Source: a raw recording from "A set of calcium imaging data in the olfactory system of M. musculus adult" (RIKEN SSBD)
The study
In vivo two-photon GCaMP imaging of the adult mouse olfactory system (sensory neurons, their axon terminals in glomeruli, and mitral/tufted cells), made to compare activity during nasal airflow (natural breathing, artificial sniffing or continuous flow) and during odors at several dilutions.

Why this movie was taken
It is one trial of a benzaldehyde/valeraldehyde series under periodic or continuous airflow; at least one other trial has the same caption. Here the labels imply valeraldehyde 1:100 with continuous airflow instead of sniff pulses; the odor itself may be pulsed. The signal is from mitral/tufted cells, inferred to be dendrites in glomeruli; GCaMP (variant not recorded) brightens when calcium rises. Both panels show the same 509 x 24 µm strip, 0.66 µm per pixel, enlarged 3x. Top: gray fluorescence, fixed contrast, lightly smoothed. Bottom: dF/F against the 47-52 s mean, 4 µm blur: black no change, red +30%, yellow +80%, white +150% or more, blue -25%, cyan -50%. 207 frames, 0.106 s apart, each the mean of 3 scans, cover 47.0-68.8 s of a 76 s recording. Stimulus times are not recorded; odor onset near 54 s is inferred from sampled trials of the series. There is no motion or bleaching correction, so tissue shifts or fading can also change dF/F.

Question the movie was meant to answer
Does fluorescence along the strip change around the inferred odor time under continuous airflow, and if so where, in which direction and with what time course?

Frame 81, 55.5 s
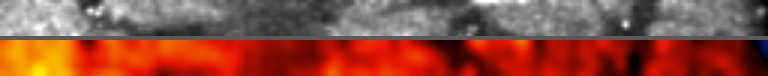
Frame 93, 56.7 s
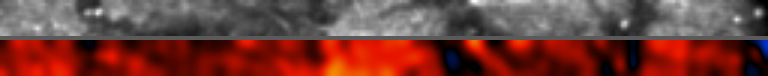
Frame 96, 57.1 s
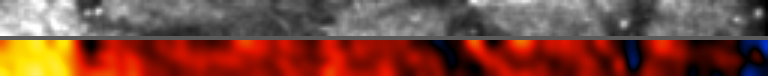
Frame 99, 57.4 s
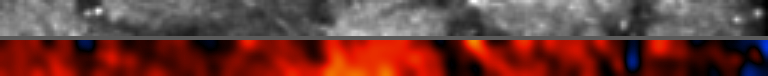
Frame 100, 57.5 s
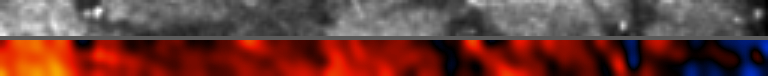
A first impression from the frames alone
Two glomeruli fire in different phases of one cycle, and the lag may lengthen over the response. Seen: the middle tuft repeatedly peaks after the end tuft (56.1, 57.3-57.4, 58.4-58.5, 59.0-59.1, 60.3 s). The lag is about 0.2 s early and nearer 0.3 s by 60.3 s, while the middle peaks fall from about +45% to about +20%. Scan order within a frame is far too fast to cause this. According to the earlier notes, the lag is only about 0.05 s for benzaldehyde. Inference: the odor sets the phase, probably through slower recruitment of lower-affinity receptors, and adaptation could delay it further. Lateral inhibition is a rival.

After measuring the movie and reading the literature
Odor sets the firing delay between two glomeruli
In one strip of mouse olfactory bulb under steady airflow, one glomerulus peaked about a quarter of a second after another in both valeraldehyde trials but only about a twentieth of a second after it in both benzaldehyde trials, and the delay was there from the first beat and did not grow steadily.

What failed or could not be tested comes first. The claimed lengthening is absent in 2 of 2 valeraldehyde trials under continuous airflow: slopes are -0.003 and -0.0005 s per cycle against a constant-lag null SD near 0.009. The first reader saw the second half of a shallow U (about 0.29, 0.21, 0.30 s), which repeats but is post hoc and weak. The cause of the delay cannot be tested here, since there are no sensory-terminal recordings of these glomeruli, no inhibition block and no stimulus trace in the movies opened. Odor is also confounded with trial order in the continuous trials. In the two periodic-airflow trials the pattern does not hold (valeraldehyde 0.048 s, benzaldehyde 0.180 s); the airflow rhythm is mixed in there, so I limit the claim to continuous airflow.

What is seen: each glomerulus gathers input from one odorant receptor type. Under steady air the response beats every 0.60 s, only during odor, so the odor was probably pulsed (inference). The middle glomerulus follows the end one by 0.250 and 0.264 s in the two valeraldehyde trials, but by 0.052 and 0.044 s in the two benzaldehyde trials. Within the middle glomerulus, 21 of 21 blocks agree in every one of the four trials. Uncorrected traces and unsaturated pixels give the same lags, averaging and sampling cannot produce the difference, and the tissue looks the same across trials (image correlation 0.94-0.96). A permanently slow indicator in the middle glomerulus is therefore not the whole cause. The delay is complete at the first pulse (0.25-0.26 s against 0.10 s), so adaptation is not needed. The middle plateau declines while its oscillation does not.

Two mechanisms remain. Late excitation fits the delayed first rise. Inhibition from earlier glomeruli, cutting troughs in sustained activity, fits the near-antiphase and the fact that the middle stays above baseline at its minima. The pre-rise dip does not decide it, since all measured glomeruli dip in benzaldehyde trials. Nor does the slow decay after the last pulse, which the middle glomerulus shows for benzaldehyde too.

Odor- and glomerulus-specific timing is known: the nearest paper opened, PMC8059884, shows it for glutamate onto mitral/tufted tufts, and PMC6397951 for juxtaglomerular cells. The probable source, Iwata, Kiyonari & Imai 2017, states odor phase coding in its title; it was not openly available and I have not read it. What remains is one glomerulus pair, two trials per odor, apparently one animal: a clean example of a known principle, without the lengthening.

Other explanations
1) Inhibition from earlier glomeruli cutting troughs in a sustained middle response (about 0.35-0.4, may coexist). For: near-antiphase, 150-157 deg; middle trough near the end peak; middle dips before its rise (-0.16 in 140, base SD 0.055); in valeraldehyde the middle stays above baseline at all its minima (+0.28, +0.19), as troughs in sustained activity would. Against: dips of -0.17 to -0.35 occur in all four glomeruli measured at onset in both benzaldehyde trials, so the dip may mark a flow or valve change. Late excitation and release from inhibition give similar traces.
2) Fixed slower indicator or dendrite kinetics in the middle glomerulus: rejected as whole cause (0.05 s for benzaldehyde in 2 of 2). Kinetics that depend on response strength remain possible; middle oscillation is weaker for valeraldehyde (0.11) than benzaldehyde (0.26).
3) Adaptation lengthening the delay: slope near zero in 2 of 2, delay complete at first pulse.
4) Trial order or slow state change instead of odor: not testable in the trials opened; the two trials per odor are self-consistent.
5) Different delivery dynamics of the two odors: cannot on its own shift glomeruli relative to each other, but a slower or longer pulse acting on receptors with different thresholds could; not testable without a stimulus trace.
6) Imaging artefact: see tried_and_rejected; unlikely.
7) Airflow secretly periodic: unlikely, since g4 oscillates only 0.03-0.04 in valeraldehyde/continuous trials against 0.28 (142) and 0.24 (139) under periodic air before odor.

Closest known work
Nearest opened: PMC8059884 (passages read), glutamate signals onto mouse mitral/tufted tufts. Same: different glomeruli respond to one odor with different latencies; one glomerulus has different dynamics for different odors; calcium and glutamate timing correlate. Differs: inhalations rather than odor pulses in steady flow; awake latencies spread over about 127 ms, smaller than 0.25 s here. Left as new: only this pair's lag under continuous airflow, and the unproven U-shape.
PMC6397951 (passages read): juxtaglomerular onset latency, ~150 ms window, depends on glomerulus and on odor; other cell type, no repeated-pulse phase.
PMC7378796 (passages read): GCaMP sniff-locking, calcium delayed 75-100 ms; no such odor comparison in the passages read.
PMC3027679 (passages read): airflow reshapes bulb responses in rat; different question.
PMC10957668 and PMC13116878: searched inside, no comparable result in the passages returned.
Iwata 2017: not openly available, not read.

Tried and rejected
Could processing have made it? The 3-scan averaging and spatial blur act equally on both regions and both odors; constant-lag simulation at this frame rate varies under 0.003 s. Motion correction is not the source (uncorrected lags the same). Saturation is not. No duplicate frames. The excerpt 47-68.8 s includes the whole response. In-plane motion at the odor frequency is small in 140/141 (0.2 enlarged px or less) but larger in 136/137 (0.6 and 0.9 px vertical). Axial motion within a cycle cannot be excluded.
Control: the same fit before odor gives amplitudes only 1.4-2.9 standard errors, so it does not invent strong rhythm, though nominal errors are somewhat optimistic.
U-shape persists for half-windows 0.40, 0.66, 0.95 s, but per-window noise SD is 0.02-0.05 s. Airflow subtraction in periodic trials was uninformative: observed 148 deg, plain suppression predicts about 155.

